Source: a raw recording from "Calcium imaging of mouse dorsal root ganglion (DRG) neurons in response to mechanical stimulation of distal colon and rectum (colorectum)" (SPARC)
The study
The authors record DRG neurons, ex vivo and still connected to the distal colon and rectum, during mechanical (distension, mucosal shear) and chemical stimulation of the gut, to characterise colorectal sensory neurons and map where they lie.

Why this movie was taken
It is one of many routine recordings across ganglia, mice and stimuli, not chosen for what it shows, and may be uneventful. T12 ganglion, male mouse, 25.8 weeks, saline group. Stimulus, read from the file name: fluid flow along the colorectal lining (20-30 ml/min in the record); onset times are not recorded. VGLUT2 sensory neurons express GCaMP6f (brighter when calcium rises); widefield. Only a small share of the neurons serve the colon. Top: fluorescence as deposited, reduced in size. Bottom: same field, aligned, each spot's rise over baseline relative to its surroundings (black none, white 4%), lightly smoothed in space and time; it hides field-wide changes, and focus shifts, movement or debris can light it up; rings or crescents when tissue shifts are probably dust. 175 frames, about 0-35 s (timed from this mouse's other recordings), one in 12 kept, so brief events can be missed. Scale not recorded.

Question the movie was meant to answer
Do any neurons in this ganglion change calcium during mucosal shear, and if so which and when?

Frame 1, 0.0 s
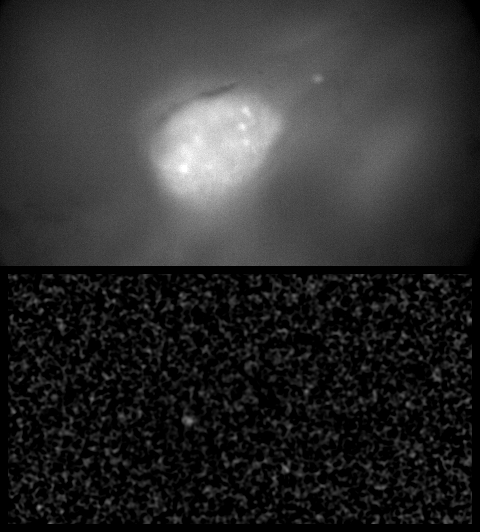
The oval T12 ganglion holds the cell bodies of sensory neurons, each sending one axon branch to the periphery and another to the spinal cord. A small minority supply the distal colon and rectum, where flow along the lining can deform their endings. In other work, such deformation opens mechanically gated channels. If the endings reach threshold, action potentials travel to the ganglion, invade the soma and open voltage-gated calcium channels. Calcium then binds GCaMP6f, which brightens quickly and fades over roughly a second or longer, so the soma reports firing that began in the gut. The experiment asks which cells, if any, do this during shear.

At this first moment the ganglion looks largely at rest. Its packed VGLUT2 neurons merge into a diffuse glow, with a few somata standing out, most clearly one near its lower edge and a small cluster at the opposite end. Steady brightness may reflect more GCaMP6f, higher resting calcium or better focus, so it does not identify colonic afferents. In the change map, only one weak spot inside the ganglion, close to the brightest soma, rises above the noise. It could be slight ongoing activity in one neuron, but a single frame cannot show this, nor whether flow has begun.

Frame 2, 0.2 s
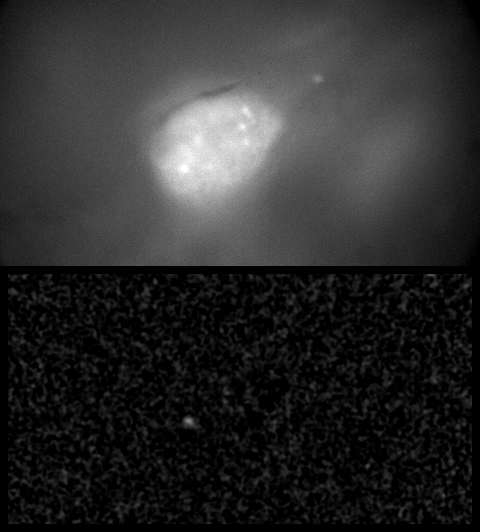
One neuron beside the ganglion's brightest soma probably still holds slightly raised calcium, while its neighbours show no detectable change. The weak spot from the first frame persists in the same place and stands out more clearly as the surrounding noise drops, so random noise is now a less likely explanation, although the temporal smoothing means the two frames may not be fully independent. It appears to lie just next to the brightest soma rather than on it, so the active cell may be a dimmer neighbour.

GCaMP6f unbinds calcium slowly enough that a signal lasting 0.2 s could be the tail of a short burst that ended before recording began, or continuing low-rate firing. A small focus shift at that cell's edge could also produce it. Because the spot was present from the start and flow onset is unknown, nothing yet ties it to shear. The cluster of bright somata at the opposite end stays quiet, showing that steady brightness and activity are separate.

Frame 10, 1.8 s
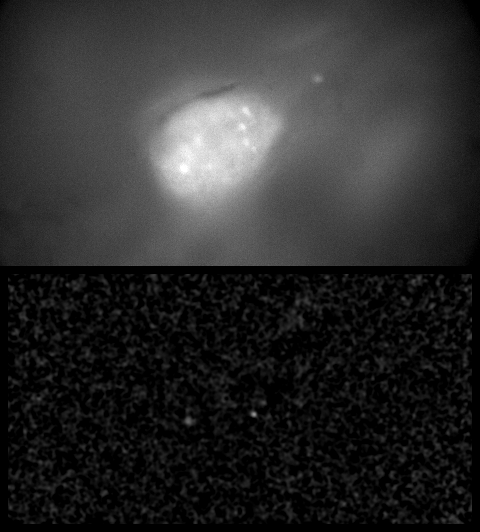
A second neuron, at the edge of the bright cluster opposite the brightest soma, probably fires between 1.2 and 1.6 s. A small spot lights up there in the change map and is still present at 1.8 s. A matching point now shows in the raw fluorescence where none stood out before, so noise is unlikely. The abrupt rise fits spikes invading a soma and opening calcium channels, with GCaMP6f reporting within a few hundred milliseconds. The spot is compact, so it could be a small soma or part of one; a particle drifting in is less likely but not excluded. A fainter spot beside it is too weak to call.

Meanwhile the first neuron's signal fades gradually over about a second without disappearing, which favours the tail of an earlier burst over steady firing, though a focus shift remains possible. The two cells are out of step, which argues against a whole-ganglion movement. With flow onset unknown, either could be spontaneous activity.

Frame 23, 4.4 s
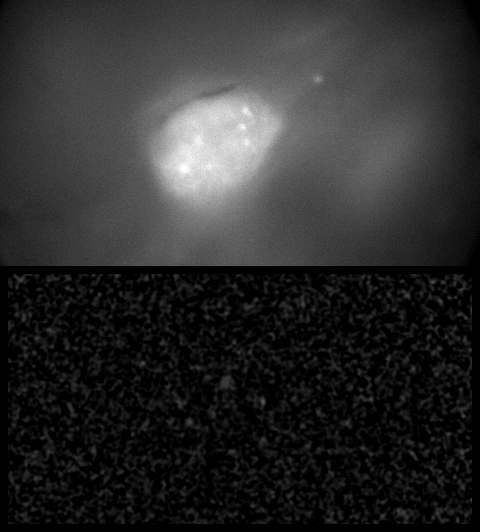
A third neuron, in the upper middle of the ganglion, may be slowly raising its calcium. A dim, soma-sized patch emerges from about 2.2 s, rises only 1-1.5% above its surroundings, and is still there at 4.4 s. Its broad, soft outline would suit a cell below the focal plane, and the gradual climb would suit a few spikes adding calcium faster than it is cleared. The ganglion does not shift while the patch grows, so movement is a weaker explanation than a slight local change of focus, which stays possible.

The first neuron's signal dips near 3.2 s, recovers at 3.6 s and is weak again by 4.2 s, on a baseline that is falling overall. Firing in brief, repeated bouts would do this, but the swings are about 1% and close to the noise.

The second neuron clears its calcium. Its spot is about half its peak by 2.0 s and lost in the noise by about 2.8 s, and its point in the raw fluorescence fades with it. An abrupt rise followed by a smooth fall over a little more than a second is what GCaMP6f does after one or a few spikes. The other cells stay out of step with it, so no coordinated response to flow is evident.

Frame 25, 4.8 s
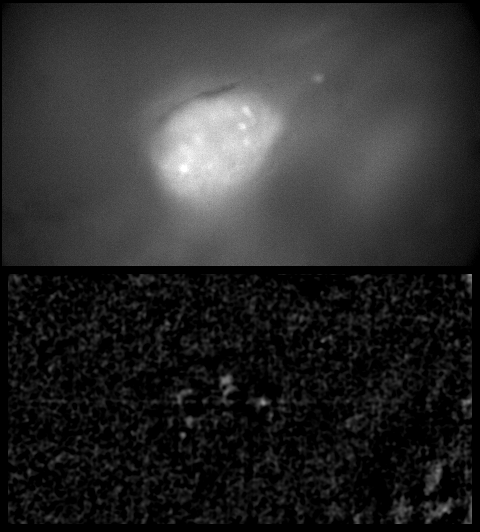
Something pulls the whole ganglion sideways between 4.4 and 4.8 s, and this is mechanical displacement rather than neurons firing together. The stabilised recording opens a blank margin at 4.6 s that is full-sized by 4.8 s, a shift of about 3% of the ganglion's length. Several spots strengthen at once, some as crescents beside dark areas, and broad patches light up in tissue beyond the ganglion. The crescents are probably dust on the optics seen against tissue that has moved. The bright somata keep their contrast, so the cells slide within the focal plane rather than leaving it.

The strongest spot, at the ganglion's edge near the bright cluster, was already faint at 4.4 s and jumps with the shift. A calcium rise there is possible, but it cannot be separated from the movement. The third neuron's patch brightened before the shift began, so movement does not account for all of it, although a crescent now forms beside it.

The pull could be flow starting, since in another shear recording and a distension recording from this ganglion the tissue also first shifts close to 4.6-4.8 s. That makes a stimulus onset near 4.6 s probable, though it could also be a gut contraction. The second neuron's burst at 1.4 s came before it.

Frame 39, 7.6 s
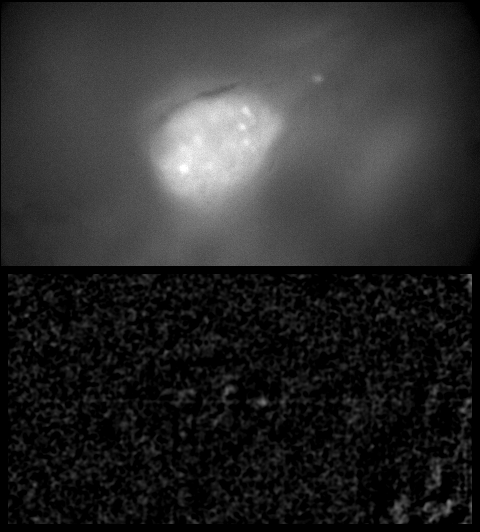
The second neuron fires again, about a second after the ganglion was pulled. Nothing marks its soma at 5.2 s. A compact spot is there at 5.4 s, peaks near 5.6 s at about 5% above its surroundings and fades to near baseline by about 7.2 s, exactly where the cell lit up at 1.4 s. A rise within a few hundred milliseconds and a smooth fall fit a few spikes opening calcium channels, followed by clearance. The ganglion is not shifting further during the rise, so movement is an unlikely cause. The burst could be a response to the pull or to flow, but the cell also fired before either was apparent.

The ganglion relaxes only partly. Its displacement drops by more than a third near 6.0-6.2 s and then holds, and the crescents are still there at 7.6 s. The upper-middle patch fades near 6.2 s, earlier than the crescents, so a weak calcium rise in a deep cell remains possible. The first neuron's spot is still clear at 5.8 s and then fades slowly.

The spot at the ganglion's edge stays bright until about 7.4 s and is weaker at 7.6 s. Sustained low-rate firing is possible, but it sits on a faint straight line crossing the whole map, probably a camera artefact that shows when the tissue is displaced, so I would not call it active.

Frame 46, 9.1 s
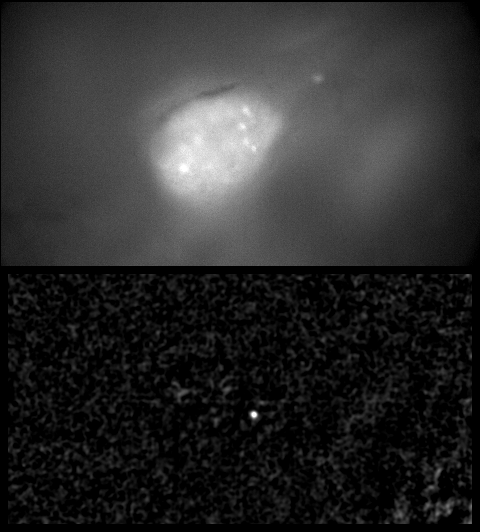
The second neuron, beside the bright cluster, fires its strongest activity so far, in two steps. Nothing marks its soma at 8.0 s. By 8.2 s it stands about 6% above its surroundings, it begins to fall by 8.8 s, and at 9.1 s it jumps again to about 10%, with a bright point at the same place in the raw fluorescence. The bright somata keep their contrast and the ganglion's displacement does not change, so neither focus nor movement explains this. Each jump fits spikes opening calcium channels in the soma. The second burst, under a second after the first, adds calcium before the first load has cleared, so the two sum. Out-of-focus glow from other cells dilutes the measured rise, so the true change is probably larger.

This is the cell that fired at 1.4 and 5.6 s, and its return to one position rules out a passing particle for practical purposes. The ganglion-edge spot weakens while this cell rises, so the two do not act together. One cell firing alone would suit a sparse colonic afferent. It was, however, already firing before the ganglion was pulled at 4.6 s, so ongoing spontaneous activity is at least as likely.

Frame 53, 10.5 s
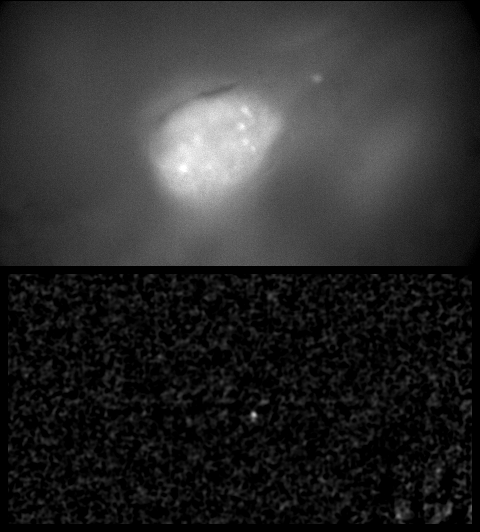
The second neuron's calcium falls after its double burst, with no sign of a sustained train. In the raw fluorescence its soma peaks near 9.1 s at about 10% above its surroundings, is at about 7-8% from 9.5 to 9.9 s and about 4-5% by 10.5 s. The change map seems to hold level from 9.1 to 9.7 s only because it saturates at 4%. A peak followed at once by a decline fits two closely spaced groups of spikes whose calcium summed, then recovery as pumps and intracellular stores remove calcium and GCaMP6f releases it slowly. A brief halt in the decline near 9.7 s could be a few later spikes, but it is within the noise.

The decay is somewhat slower than after the smaller bursts, as expected for a larger calcium load. The ganglion's displacement begins to ease from about 9.9 s, too slight and too gradual to produce the fall. No other ganglion neuron convincingly joins in. That rules out a widespread detectable response here, but cannot say whether flow drove this cell.

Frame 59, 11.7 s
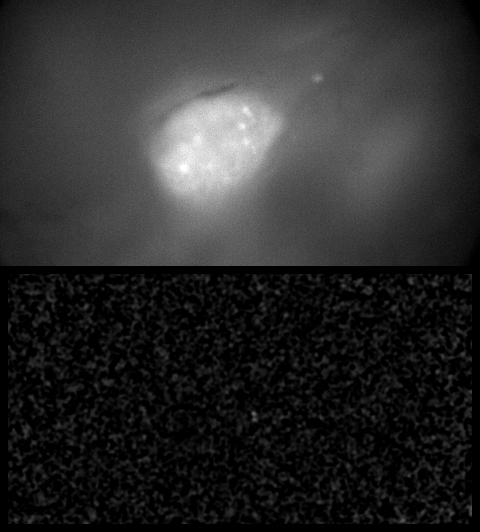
The second neuron is clearing the calcium from its double burst, with no sign of renewed firing. Its spot weakens from 10.5 s and by 11.7 s is barely above the noise in the change map, and its bright point in the raw fluorescence has largely faded. Neighbouring somata in the cluster keep their contrast, so loss of focus does not explain the drop.

The fall follows a roughly exponential course with a time constant near 1.7 s and no clear step back up, as expected if spiking has largely stopped and pumps and intracellular stores are removing calcium. This suggests a larger load than in the single bursts near 1.4 and 5.6 s.

Meanwhile the ganglion slides back to where it began: its displacement reaches zero at 10.7 s, about six seconds after the pull, and the crescents and the patches in tissue outside fade with it. The second neuron's calcium passes through this return without a step, which confirms that its signal does not come from movement. No other ganglion neuron lights up. Whatever pulled on the preparation has relaxed, but that alone does not show that flow has stopped.

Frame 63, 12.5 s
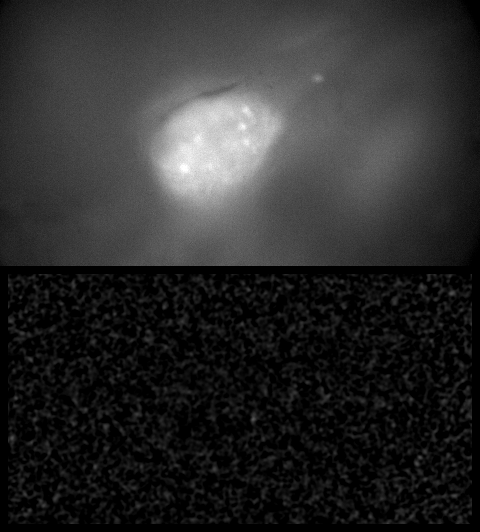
The ganglion is back near rest, and the second neuron is probably holding only a trace of the calcium from its double burst. A faint mark persists at its position through 12.5 s, little stronger than the surrounding noise, with no step back up. The whole transient has therefore lasted a little over four seconds from its first rise near 8.2 s, which would suit slow calcium removal after two summed groups of spikes, or a few scattered late spikes.

No other neuron rises above the flicker, including the first cell beside the brightest soma, and the cluster somata keep their steady glow and sharpness. With the tissue this still, a strong new burst in a focused cell should have been visible, so the quiet probably means little firing here. Deep cells or single spikes could still be missed, and without flow timing it cannot be read as a failure to respond to shear.

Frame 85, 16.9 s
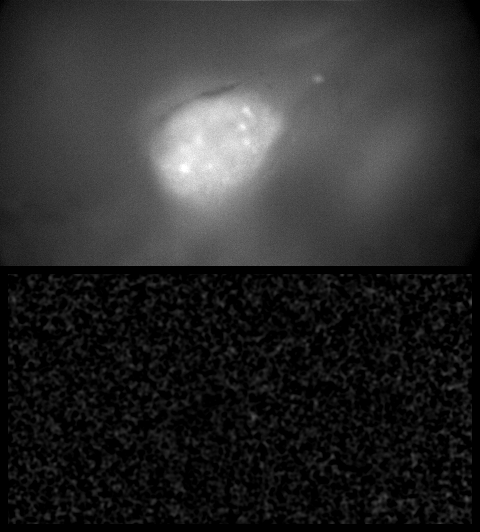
The second neuron, beside the bright cluster, fires again in a single, shorter burst. Its residual mark fades into the noise by about 13.7 s, so calcium from the earlier firing appears cleared. Nothing is there at 14.9 s. At 15.1 s a compact spot stands out at the same place and peaks near 15.3 s at 6-7% above its surroundings. It is down by about half at 16.1 s and only a trace by 16.9 s. A rise within a few hundred milliseconds and a fall with a time constant near one second suggest a brief group of spikes and a smaller calcium load than near 9 s.

Neighbouring somata keep their sharpness, the tissue is still and no crescents appear, so movement is unlikely. Return to the same position strengthens the case for one repeatedly active cell rather than drifting particles. Its bouts are irregularly spaced, which could be intermittent spontaneous firing or repeated activation of a colonic ending by uneven flow; without stimulus timing these cannot be separated. No other neuron joins it.

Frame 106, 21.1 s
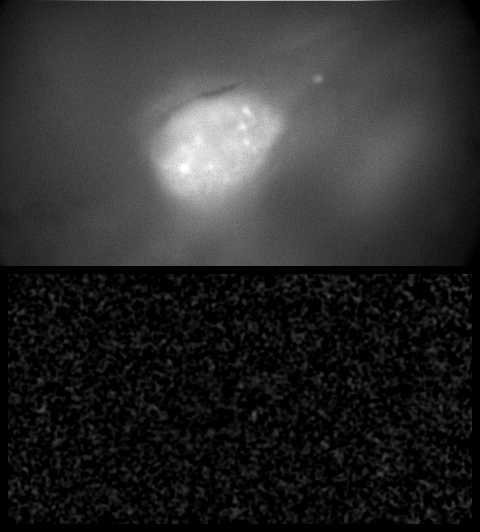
The second neuron, beside the bright cluster, fires another short burst. Its calcium is in the noise at 18.3 s and still near baseline at 18.9 s. It steps up by 19.1 s and peaks near 19.3 s at 6-7% above its surroundings, with a matching point in the raw fluorescence. By 19.7 s the spot is already fading, and it is only a trace by 21.1 s. This closely repeats the burst that began at 15.1 s in height and decay, so the cell probably fires a similar small group of spikes each time, then clears the calcium in about two seconds. The larger rise near 9 s looks like two such bursts close enough together to sum.

The cluster somata stay sharp, the tissue is still and no crescents form, so movement is unlikely. The two latest bursts are four seconds apart, much like the first two, but the gaps between have differed, so there is no steady rhythm. Intermittent spontaneous firing and repeated activation by flow both remain possible, and no other neuron joins in.

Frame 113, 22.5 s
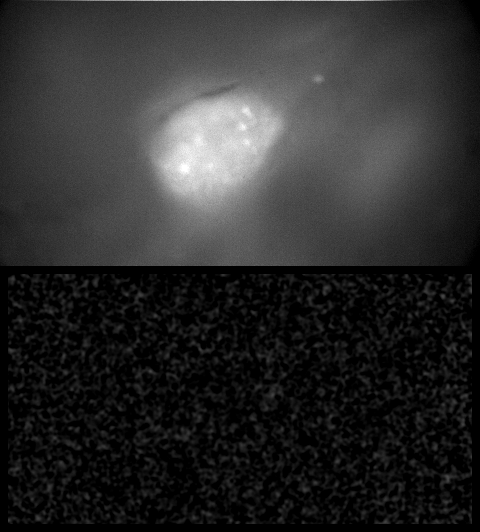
The ganglion is quiet, and the second neuron has probably cleared the calcium from its last burst. The trace at its soma, still just visible at 21.1 s, sinks into the noise by about 21.7 s and does not step back up by 22.5 s. The burst that began at 19.1 s therefore took a little over two seconds to clear, as expected if a few spikes let in a small calcium load that pumps and intracellular stores soon removed.

A very faint, diffuse patch lingers at the ganglion's edge near the bright cluster from about 22.1 s. It is barely above the flicker and lies close to the spot that grew during the earlier displacement. The tissue is not shifting now, so weak firing in a deep cell is possible, but the patch is too dim to call. The cluster somata stay sharp and steady, so a strong burst in a focused neuron should have shown. This pause does not reveal whether flow was on or off.

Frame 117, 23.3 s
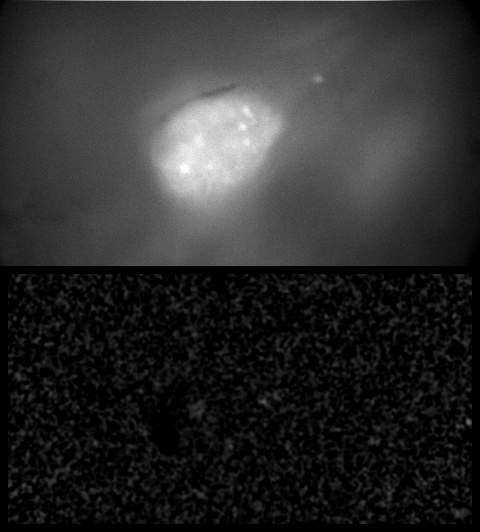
No neuron clearly fires while something passes across part of the ganglion and dims it. The shadow arrives from the tissue beside the brightest soma near 22.5 s, is deepest at 22.9 s, when it takes about 3% of the light from that soma's neighbourhood, and by 23.3 s has moved along the ganglion's margin. Falling calcium cannot explain this: resting neurons have little to lose, GCaMP6f releases it slowly, and the shadow spans many cells, extends beyond the ganglion and travels. The ganglion holds its position, so it is not tilting or slipping; an out-of-focus object in the bath fits best.

A faint, soma-sized glow appears beside the shadow from 22.9 s, over a moderately bright soma in the ganglion's middle. It is probably not a calcium rise, since the soma hardly changes against the unshaded part of the ganglion and the map compares each spot with its dimmed neighbours.

A speck at 23.3 s lies at the ganglion's edge, where the bright spot stood during the displacement, and not on the second neuron, which stays at baseline. It is 1-2% above its surroundings, compact and in place, so a weak calcium rise in an edge cell is possible.

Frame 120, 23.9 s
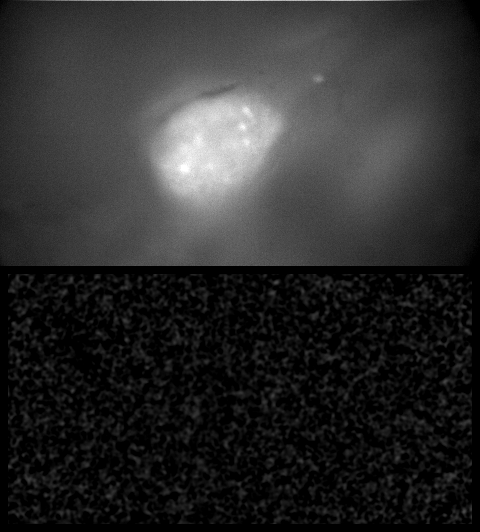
The ganglion returns to rest, and the last disturbance involved no real loss of calcium in its neurons. The shadow leaves the ganglion's margin at 23.5-23.7 s and passes out into the surrounding tissue, where little of it remains by 23.9 s. It has crossed a distance close to the ganglion's own length in about a second and a half and left the cells behind it as bright as before, as expected of something out of focus moving through the bath.

The glow over the mid-ganglion soma weakens from 23.5 s and is barely above the flicker by 23.9 s, as the shading beside it goes. This again suits changed contrast with dimmed neighbours rather than calcium.

The speck at the ganglion's edge is weaker by 23.7 s and lost in the map's flicker by 23.9 s. It stayed in place while the shadow moved, so weak firing in an edge cell remains possible. The second neuron shows no rise at all here, though a single spike cannot be excluded.

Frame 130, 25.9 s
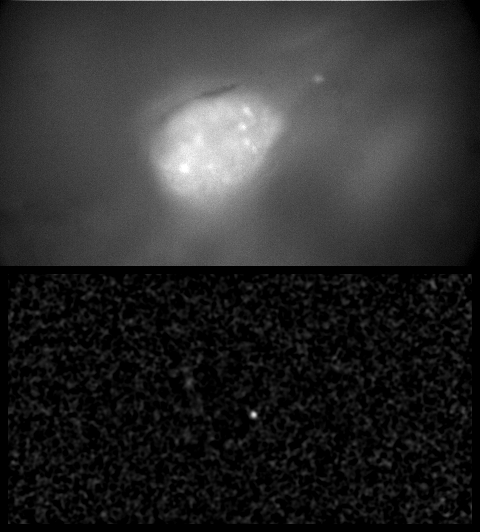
The second neuron, beside the bright cluster, fires again after more than six seconds without a burst. Nothing marks its soma at 25.5 s, but by 25.7 s it stands about 7% above its surroundings, and at 25.9 s it is a strong, compact spot with a matching new point in the raw fluorescence. The cluster somata stay sharp and the tissue is still, so spikes opening calcium channels explain this better than movement. The longer gap also argues against a steady rhythm, leaving irregular spontaneous firing or uneven activation by flow.

A weaker spot at 24.3-24.5 s lies slightly outward, at the ganglion's edge, so it is not the start of this burst. It returns to the same place as the speck at 23.3 s, reaches 2-3% above its surroundings and fades within about a second while the tissue holds its position. That makes a small calcium rise in a second, dimmer or deeper cell possible, though it came with a faint streak along the edge and is much weaker than the second neuron's bursts. A dim, elongated patch in the upper ganglion at 25.9 s is too weak to call active.

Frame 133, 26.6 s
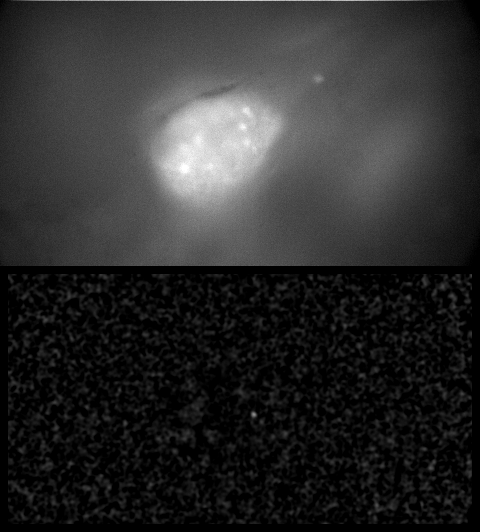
The second neuron's latest burst was brief, and its calcium is already being cleared. Its soma is brightest at 25.7-25.9 s, then weakens through 26.1 and 26.4 s and is clearly dimmer but still present at 26.6 s. The matching point in the raw fluorescence fades too, while the cluster somata stay in place and about as sharp, so a focus shift is unlikely. With no second step up, this resembles the single bursts that began at 15.1 and 19.1 s more than the summed pair near 9 s. A small group of spikes, followed by pumps and stores removing calcium, would explain it. The intervals between bursts vary, but the height and decline are similar each time, as expected if one cell clears similar small loads.

The elongated patch in the upper ganglion is gone by 26.1 s, too short-lived and faint to count as a neuron firing. A dim, diffuse area in mid-ganglion at 26.6 s is equally uncertain. No other cell joins in.

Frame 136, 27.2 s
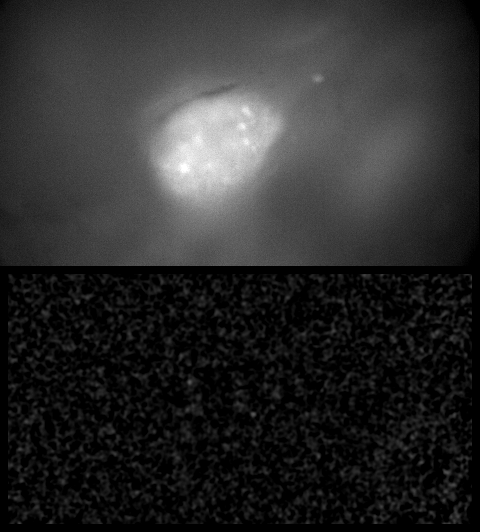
The second neuron is still clearing calcium from its burst at 25.7 s, with no sign of new spikes. Its spot dims through 26.8 and 27.0 s, and by 27.2 s its soma keeps roughly a third of its peak rise, while the point in the raw fluorescence sinks back toward the ganglion's glow. The decline has a time constant a little over one second, much as after the bursts at 15.1 and 19.1 s. That suits a similar small calcium load being removed by pumps and stores, although GCaMP6f's own slow calcium release may set part of this pace.

At 26.7 s the whole preparation makes a small, sudden sideways step, under 1% of the ganglion's length, and the tissue outside dims by about 1%. The neuron's decline continues through it without a jump, so its signal is not movement. This may be something mechanical changing in the gut; the other shear recording from this ganglion also shows an abrupt disturbance at 26.7 s, so flow may be ending here, though nothing in the movie marks it directly.

The dim mid-ganglion area breaks up by 27.2 s, and a faint speck in the upper ganglion is barely above the flicker. No other cell joins the second neuron.

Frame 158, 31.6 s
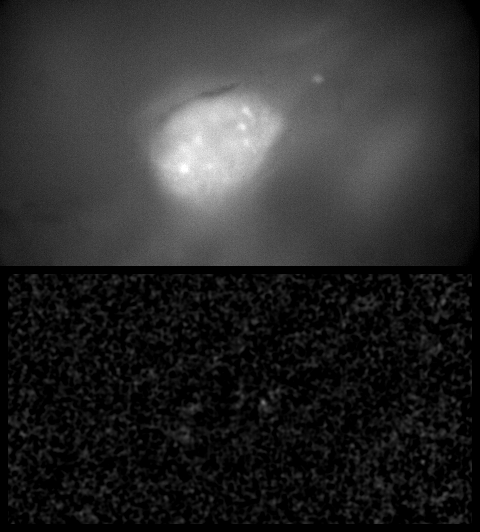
The ganglion is mostly quiet, and the second neuron fires no clear burst. The last of its calcium from the burst at 25.7 s is lost in the noise by about 28.4 s, and no compact spot or new point of raw fluorescence returns at its soma. Its earlier bursts took over a second to clear, so a similar one should have left a mark between samples, although single spikes could be missed. The nearly six seconds since its last burst is within the range of its earlier pauses, so this silence need not mean that it has stopped or that flow has changed.

A weak, compact spot appears at the ganglion's edge, slightly outward from that soma, at 31.2 s and is still there at 31.6 s. It stands about 3% above its surroundings, in the place that brightened at 23.3 and 24.5 s. The rise comes within one or two samples, which would suit a small group of spikes in a dimmer or deeper neuron. Slight movement along this sharp border of brightness is an alternative, since fainter marks elsewhere on the edge and dim patches around the brightest soma also come and go. I would call it a possible second active cell, not an established one.

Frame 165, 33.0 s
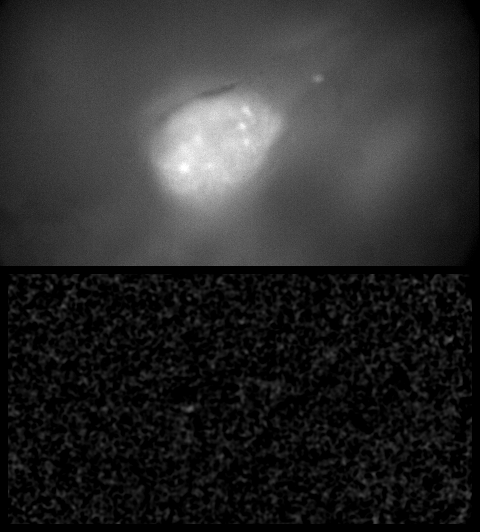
The second neuron still shows no clear burst, and the main change is a dimming shared by the whole field. From 31.6 to 32.2 s the ganglion loses about 2-3% of its light and the tissue outside it about 5%, and both only partly recover by 33.0 s. Neurons clearing calcium would not darken tissue beyond the ganglion, so something probably shades the preparation or changes its background light. The change map hides this shared loss but lets the bright, focused cells stand out slightly, which explains the faint marks around the brightest soma.

No compact spot returns at the second neuron's soma by 33.0 s. About seven seconds have passed since its last onset, similar to the gap before its burst at 15.1 s, so the silence still fits irregular firing and does not show that flow has stopped.

The mark at the ganglion's edge began before the dimming, holds until 32.0 s and fades by 32.4 s, so it lasted about a second in one place, as a weak calcium transient might. A separate, diffuse patch farther along the edge then takes over and fades by 33.0 s, which suits the changing light better.

A small crescent near the moderately bright mid-ganglion soma from 32.6 s, beside a darkened area, suits movement or dust rather than calcium entry.

